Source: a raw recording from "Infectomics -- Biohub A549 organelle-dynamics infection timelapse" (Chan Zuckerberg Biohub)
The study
Live A549 human lung adenocarcinoma cells carrying fluorescent reporters are imaged over time on Mantis, a correlative label-free and light-sheet microscope, with or without virus. For this marker pair the record lists nine uninfected fields (well B1) and nine dengue fields at MOI 5 (well B2).

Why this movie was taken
It is one control field from well B1, with no virus or vehicle added, for comparison with the dengue well. Top panel: fluorescence, green = H2B (nucleus), magenta = CAAX (plasma membrane). Bottom panel: label-free phase of the same field, one plane. No channel reports infection. There are 44 frames, 28.1 min apart, from 4 h to 24.13 h after the other wells were infected (taking the archive's 'hours post perturbation' as the first frame); 0.182 µm per pixel. Fluorescence is the archive's projection, which may not span the cells' whole depth, at fixed contrast with gamma 0.7; the brightest parts can saturate. Bleaching, drift and focus are uncorrected. Fields of one well may overlap, so they are not independent replicates. The field was not chosen for what it shows and may be uneventful.

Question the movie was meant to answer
How do the nuclei, plasma membranes and overall form of uninfected A549 cells look and behave over about 20 h of imaging?

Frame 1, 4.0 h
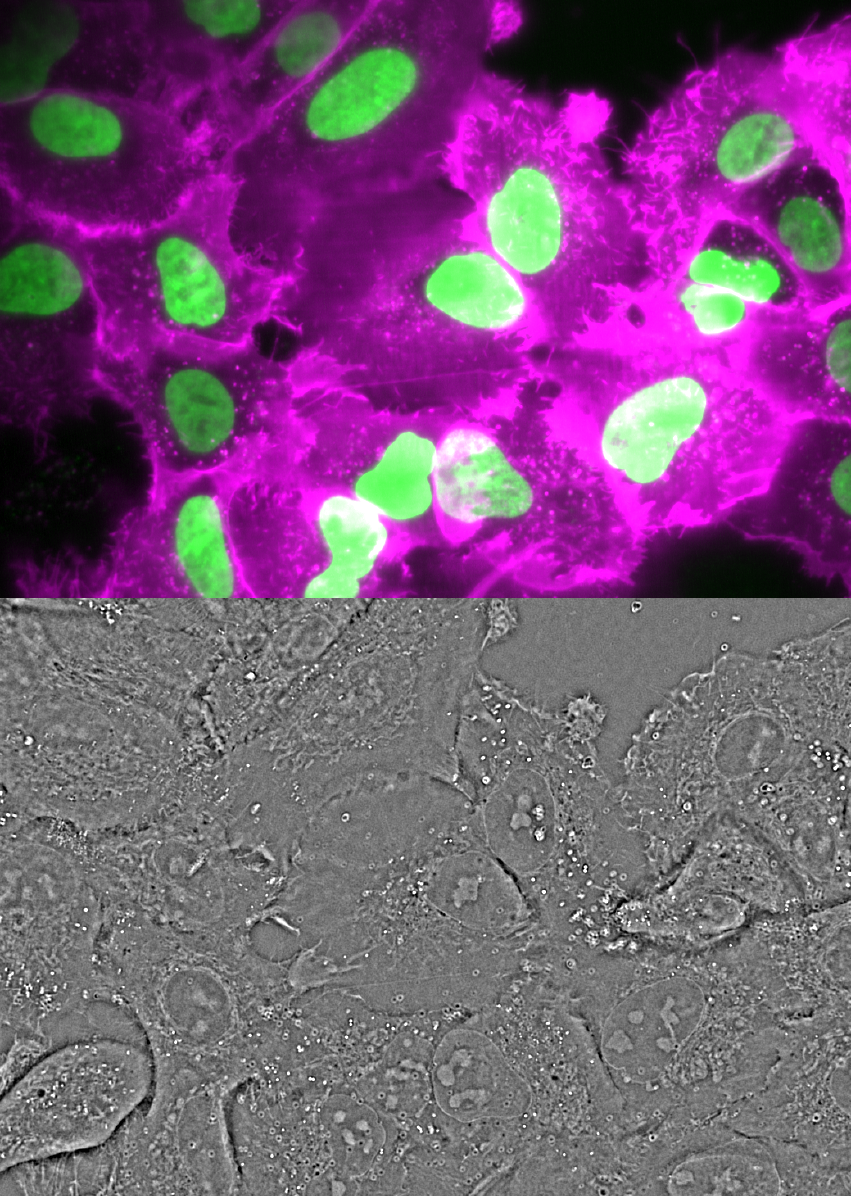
These are A549 cells, a lung adenocarcinoma line derived from alveolar type II-like epithelium, growing as a loose, flat sheet. H2B, a core histone, reports chromatin. The CAAX tail is lipid-modified, which anchors its reporter in the plasma membrane and some internal membranes. A549 cells typically spread, crawl, ruffle and divide about once a day, so 20 h could capture roughly one cycle. With no virus added, this field gives the baseline against which dengue-exposed cells will be judged.

The cells are well spread and mostly, perhaps all, in interphase: most nuclei are smooth ovals with diffuse H2B, and phase shows intact outlines and prominent nucleoli. No condensed mitotic plate is evident. A compact cell at the right has closely apposed, lobed nuclear bodies, possibly a multilobed nucleus or overlapping cells. CAAX marks overlapping, fringed borders and short surface projections, suggesting active membrane edges, plus cytoplasmic puncta that are probably endosomal. The upper gap is truly bare in phase, leaving room to spread, but the dark lower-left area holds a thick cell with little reporter. Expression therefore varies widely, and brightness alone cannot report DNA content or health, especially where nuclei saturate.

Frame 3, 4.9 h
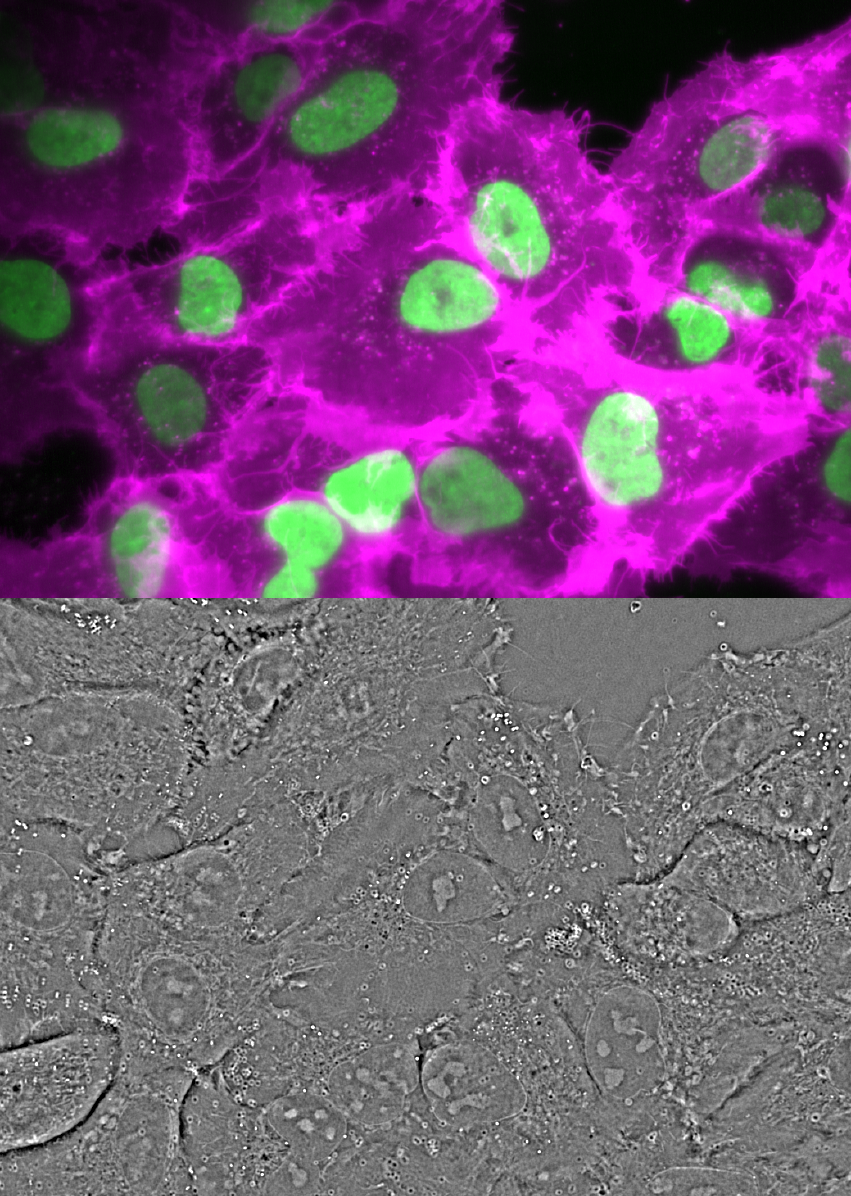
The sheet is remodelling its contacts rather than growing. A small hole between cells left of centre, still open at 4.5 h, is sealed by 4.9 h, while a new narrow gap bridged by membrane threads has opened nearby, at the border of the upper-left cell. Spreading lamellae probably close one space while traction pulls another apart, leaving retraction fibres. The blebby protrusion at the bare area is gone, and thin filopodia-like processes now line that edge.

The compact right-hand "lobed" nucleus is better read as two cells: CAAX runs between the two H2B bodies, which move slightly apart, and phase shows two adjoining bodies. They may be sisters from a division before recording, although the division itself was not seen and overlapping neighbours remain possible.

H2B dims in many nuclei together, so bleaching or focus is likelier than chromatin loss; less saturation reveals H2B-poor areas matching nucleoli in phase. No cell visibly enters mitosis.

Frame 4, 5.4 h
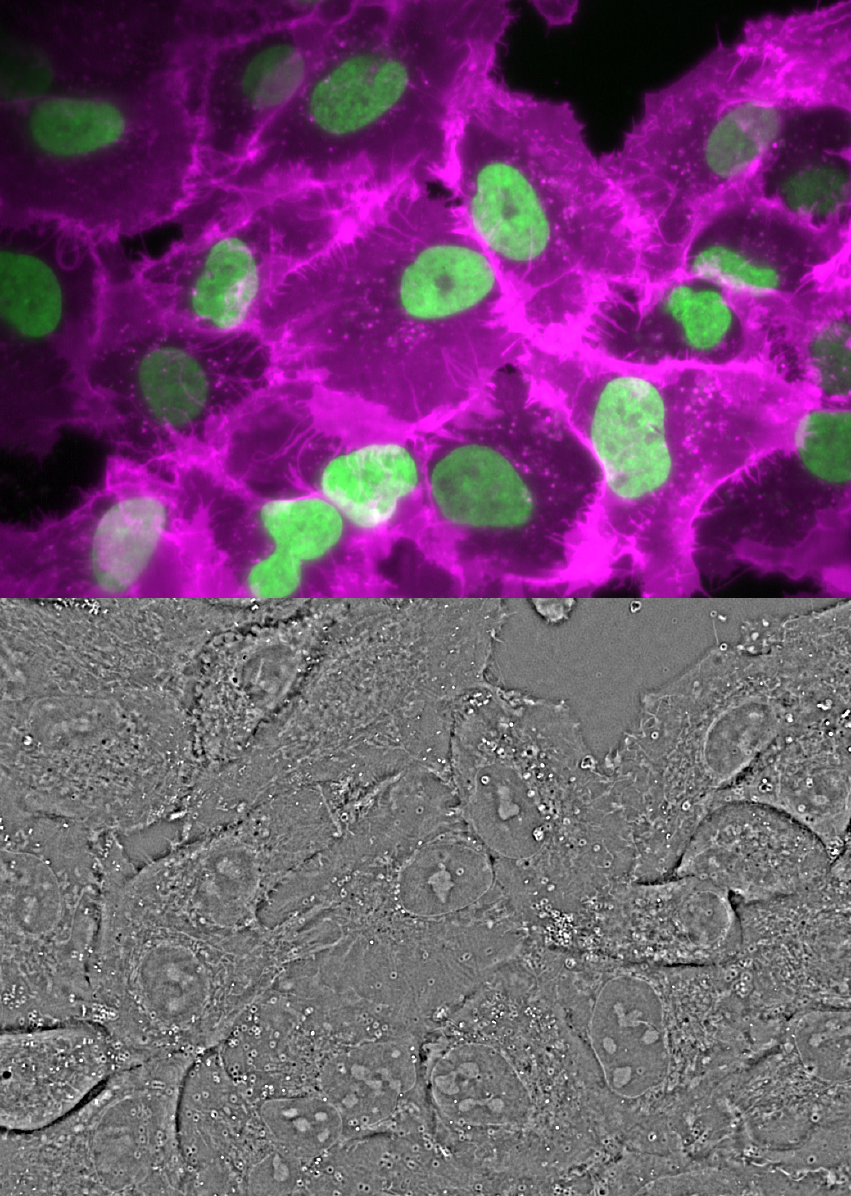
The cells keep repositioning overlapping lamellae while their bodies stay largely in place. Most nuclei shift together by about 2 µm, and other fields of the same well shift the same way, so this is stage drift rather than coordinated migration. Right of centre, the broad CAAX-rich overlap breaks into narrower, spiky borders, exposing more of the low-reporter cell below and of the compact pair. Withdrawal of the overlying lamellae, probably by actomyosin-driven retraction, would explain this; spreading of the low-reporter cells could contribute, and slight overall CAAX dimming may exaggerate it.

The pair's nuclei move a little further apart and phase now separates the two bodies more clearly, strengthening the two-cell reading, though their shared origin remains unproven. The gap beside the upper-left cell persists as a smooth, bare patch in phase with fewer bridging threads, consistent with retraction fibres detaching. Most filaments along the large bare area's edge have also gone.

Most nuclei retain interphase outlines and nucleoli; one left of centre becomes narrower and indented, probably from local cytoskeletal stress. The exception is the broad nucleus below the large bare area, whose H2B has become clumped and mottled without clear nucleoli in phase. That could be early chromatin condensation, in prophase, although the cell is still flat and has not rounded.

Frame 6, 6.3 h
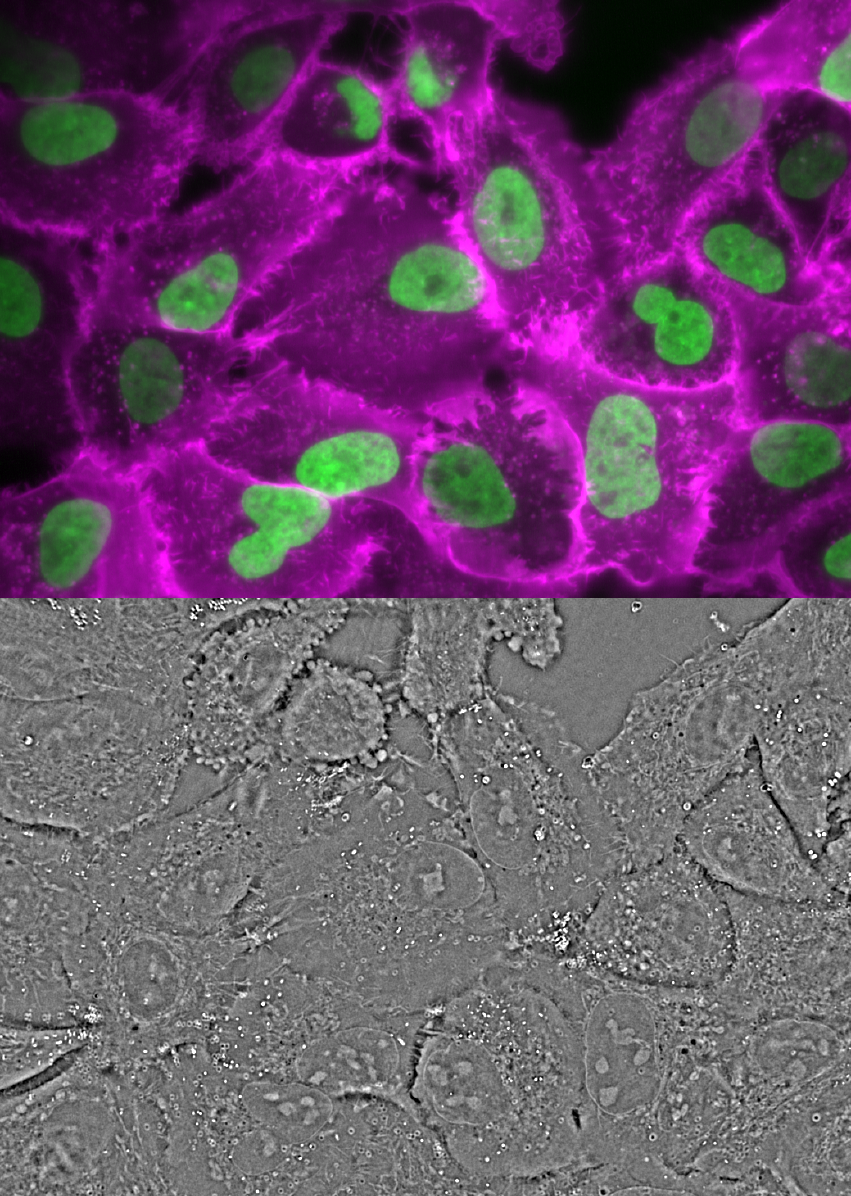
One cell below the upper bare area has divided. Its broad oval nucleus, already mottled at 5.4 h, became a ragged, compact H2B mass inside a rounded cell by 5.9 h, in prometaphase or metaphase, and by 6.3 h two crescent-shaped chromatin masses occupy separate CAAX-bounded daughters. The chromosome split and most of cytokinesis therefore fit within one 28-min interval; final abscission cannot be judged. The mottling half an hour before rounding fits prophase.

Rounding, driven in other cells by a contractile actomyosin cortex together with osmotic swelling (PMC7423972), pulled the margin in and left radiating retraction fibres. The daughters now have blebby edges, and bare gaps lie where their mother had been spread.

The right-hand pair is now clearly two cells with CAAX between them; the lower cell's nucleus is itself bilobed. Below, overlying lamellae have withdrawn further, leaving a low-reporter cell with a smooth, CAAX-rich rim.

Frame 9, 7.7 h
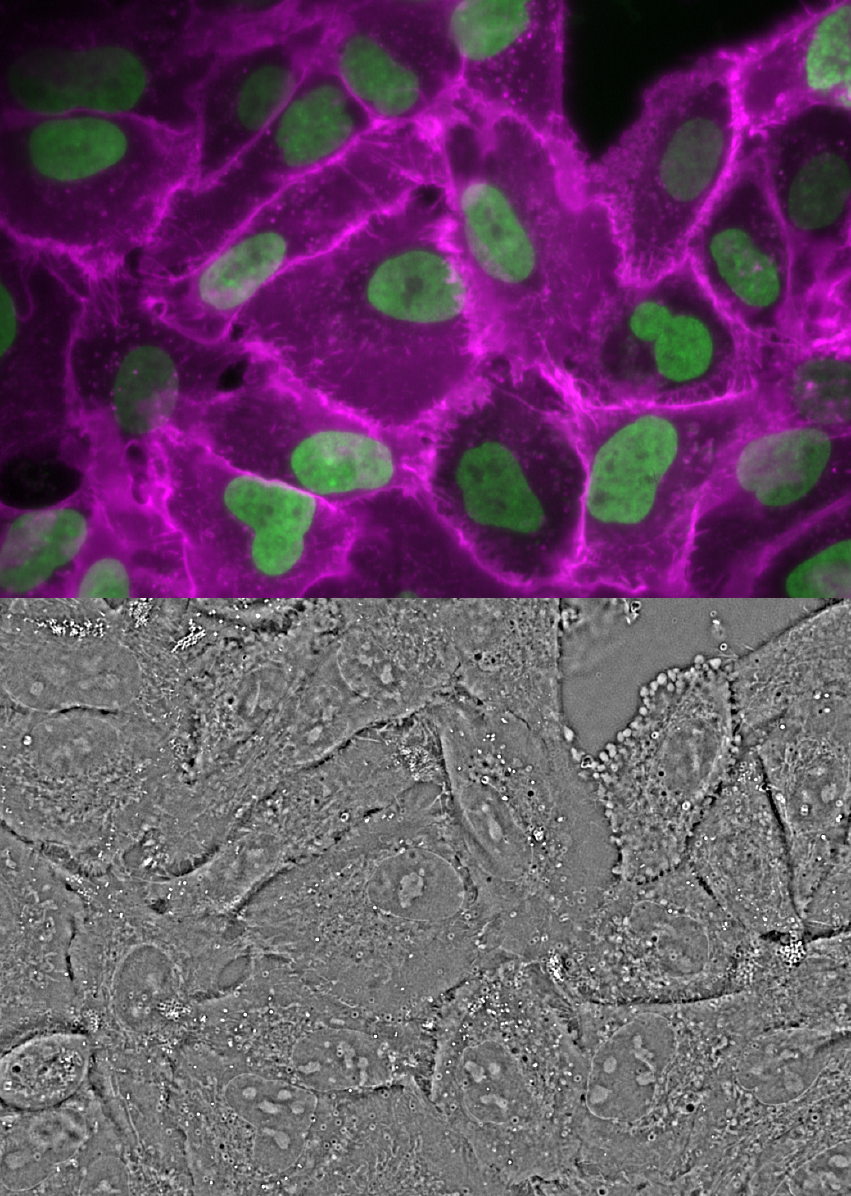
The division is finishing: both daughters are rebuilding interphase nuclei and respreading. Their crescent-shaped chromatin had become rounded nuclei by 6.8 h, and these are now larger, smoother ovals with nucleoli in phase, fitting chromatin decondensation, nuclear-envelope reassembly and entry into G1. Their blebs have subsided and lamellae have refilled the gaps left by mitotic rounding, probably as cortical contractility falls and adhesions re-form. A CAAX-rich border separates them; abscission remains unresolved.

Elsewhere, the cell on the right flank of the bare area withdraws its margin and blebs along it by 7.7 h. Its H2B remains an uncondensed oval, so local contraction is likelier than mitosis, though early rounding is possible. The thick, low-reporter cell at lower left becomes a compact oval by 7.3 h; without readable H2B, mitosis, simple detachment and injury cannot be distinguished.

The bilobed nucleus persists, while the lobed one at lower left becomes heart-shaped without dividing, suggesting stable nuclear lobulation and mechanical reshaping, respectively.

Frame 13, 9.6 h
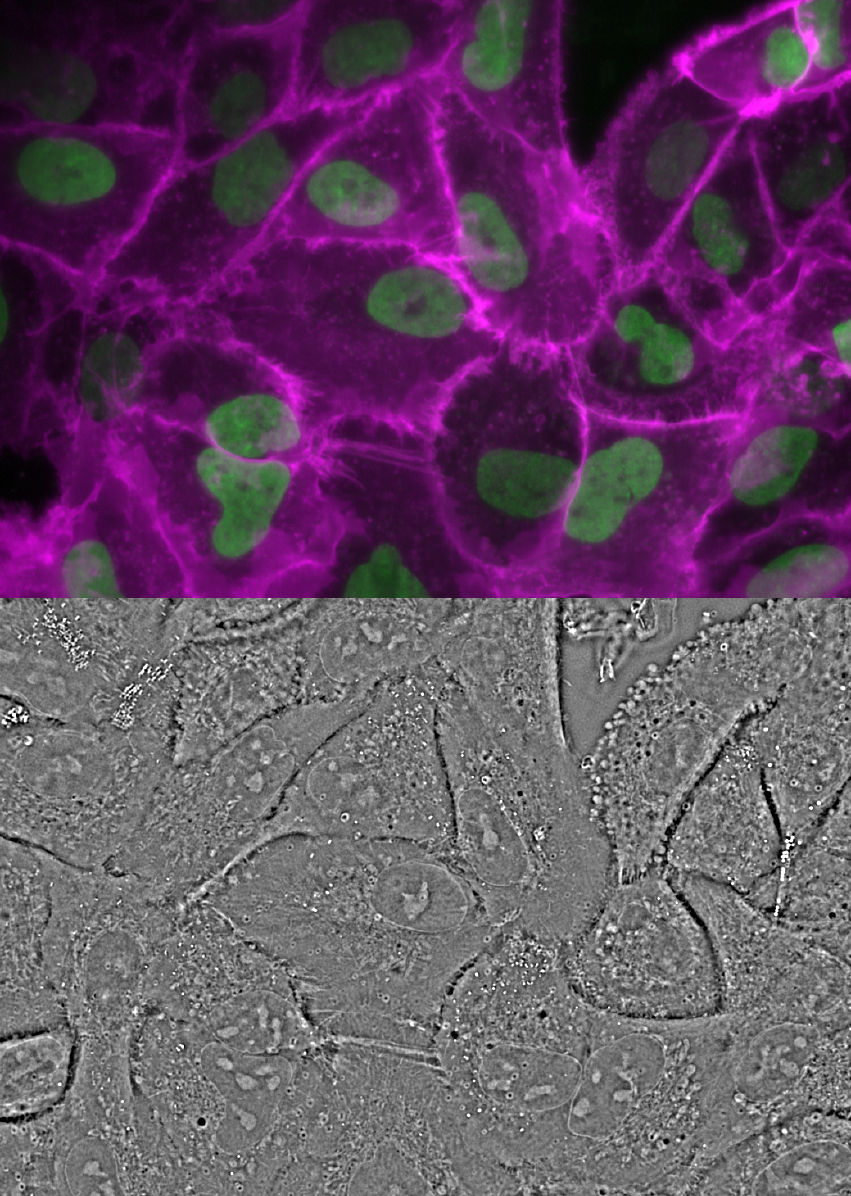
A second cell has divided, at the upper-right corner beside the bare area. It rounds up by 8.2 h with ragged, condensed H2B and fan-like retraction fibres. By 8.7 h its chromatin is already in two masses, one bar-shaped and the other cut by the field edge, and the daughter in view has begun to flatten with a blebby margin. Chromosome separation therefore again fits within one 28-min interval. By 9.6 h two rounded nuclei are separated by a CAAX-rich border.

Interphase cells are now visibly migrating, not just reworking margins. Left of centre, an elongated cell moves toward the bare area, its nucleus travelling about 25 µm, and becomes broader and triangular. One below it moves about 15 µm the other way, and its nucleus comes to rest against the heart-shaped nucleus. Both distances far exceed the stage drift. Taut threads trail behind the second cell, probably retraction fibres still anchored where its rear adhesions let go.

The cell flanking the bare area keeps blebbing for about two hours with an oval, uncondensed nucleus, so early mitotic rounding is now unlikely; persistent cortical contractility or weak membrane–cortex attachment fits better. The bilobed nucleus persists. The lower-left cell stays compact without visibly dividing, which makes ordinary mitosis less likely.

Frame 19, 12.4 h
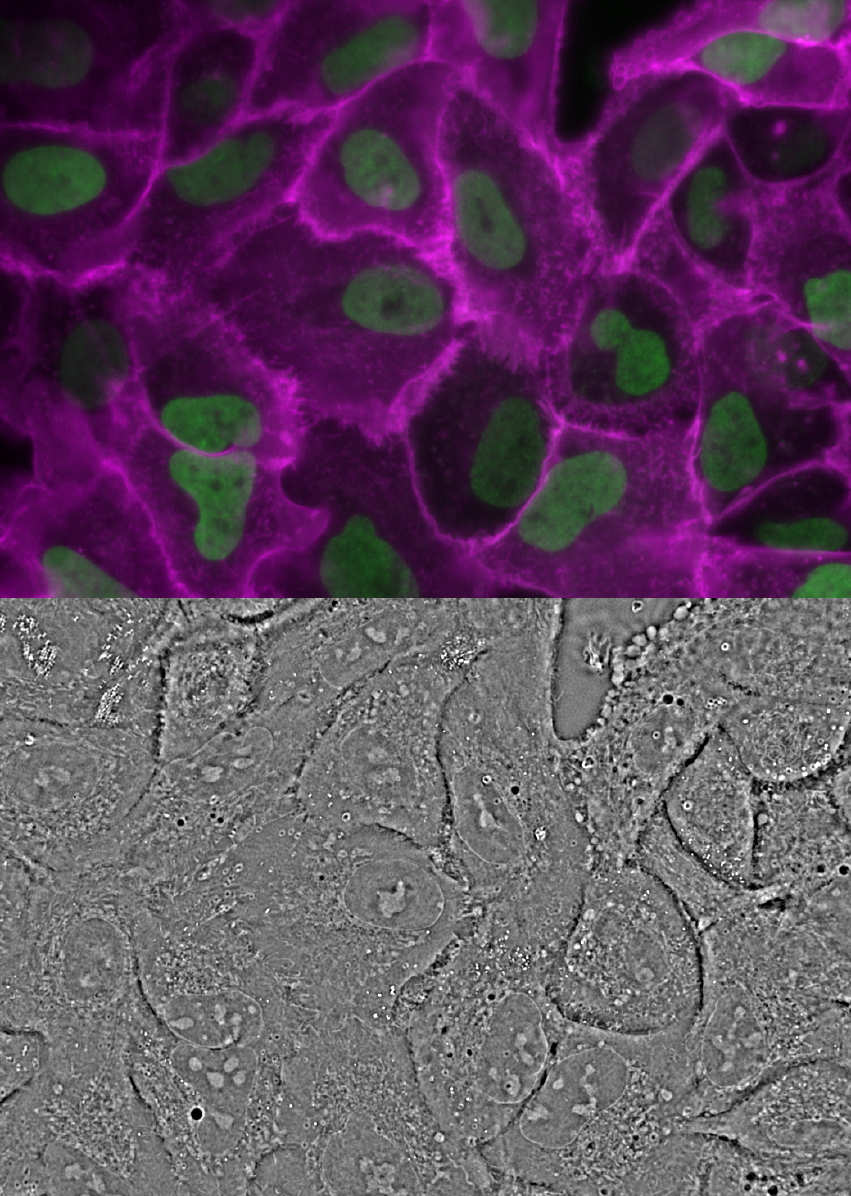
The sheet is closing its remaining space by spreading and rearrangement, with no new division visible. The large bare area narrows, mainly as a cell from the upper-right division flattens and sends a CAAX-rich lamella along its edge. That cell's nucleus enlarges from the small oval of 9.6 h to an elongated body by 10.1–10.6 h and turns to lie along the margin by 11.5–12.4 h, fitting G1 re-entry and respreading. The flanking cell still blebs.

Several nuclei turn as their cells change shape: the one in the smooth-rimmed, low-reporter cell goes from nearly horizontal to upright, gradually from 10.1 h. Cytoskeletal forces on the nuclear envelope probably drive this. Near the upper right, another nucleus becomes kidney-shaped without condensing, suggesting local indentation. The trailing threads at lower centre fade by about 11 h, consistent with release or coverage by spreading membrane.

The bilobed nucleus persists. The compact lower-left cell keeps a strong phase outline until about 10.6 h, then by 11.0–11.5 h the part still in view has a faint outline, so it has probably flattened without dividing; much of it has left the field.

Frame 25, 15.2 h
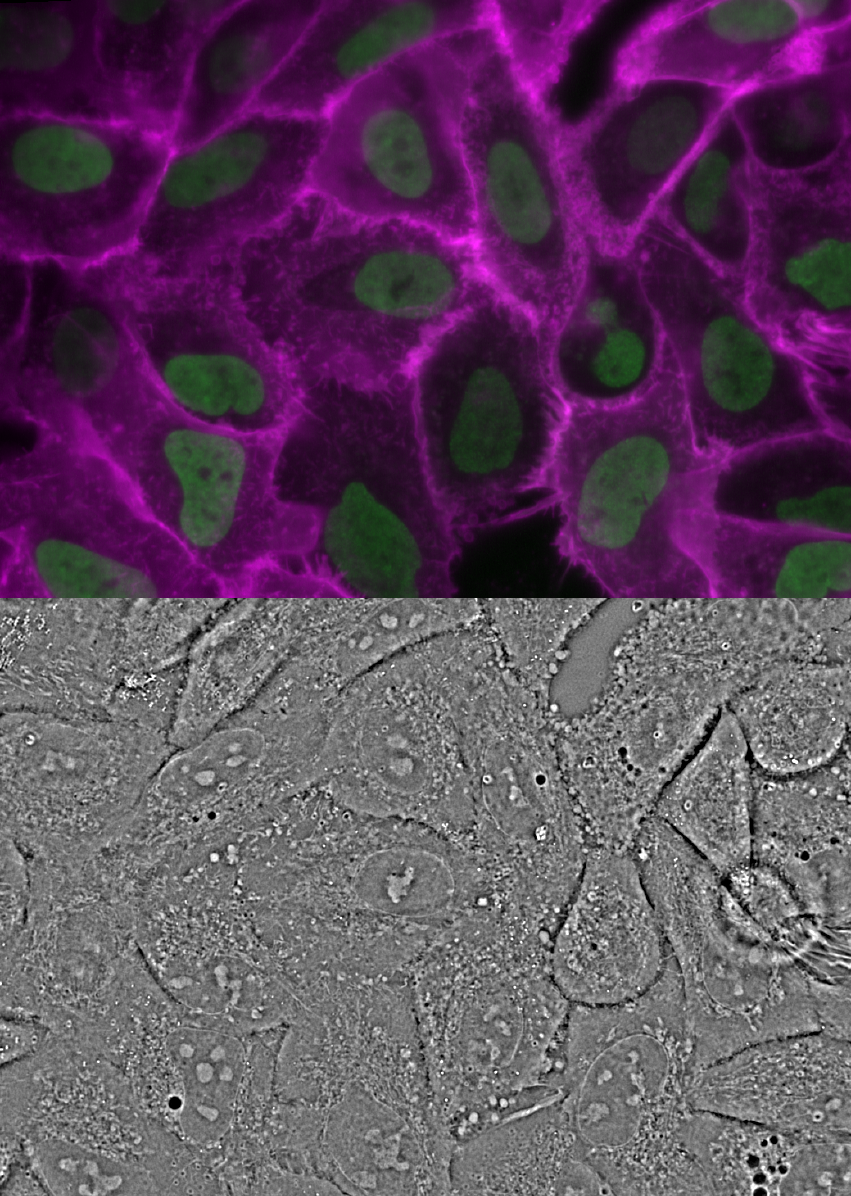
The sheet is still trading contacts: as the upper bare area narrows, two lower cells part. From 14.3 h, the smooth-rimmed, low-reporter cell and its right neighbour separate, leaving a widening CAAX-poor space edged by spikes and threads, probably retraction fibres. Phase still shows fine texture there, so a dim cell or thin lamella may occupy it. The low-reporter cell's rim becomes fringed, fitting renewed edge activity.

The cell with the bilobed nucleus narrows into a teardrop between neighbours. Its smaller lobe dims by 15.2 h, perhaps by moving out of focus; nuclear separation is unproven. The kidney-shaped nucleus is oval again, supporting reversible indentation, and the two nuclei pressed together at lower left have drawn apart.

At the right edge, a low-reporter cell rounds abruptly. At 14.8 h it was flat with a faint, oval, uncondensed H2B nucleus; by 15.2 h it is a raised, ringed body in phase with CAAX-marked fibres radiating from it, and that nucleus is no longer readable. Mitotic rounding would leave just such retraction fibres, but detachment could too. The adjacent ragged H2B nucleus belongs to another cell and shows no chromosome separation.

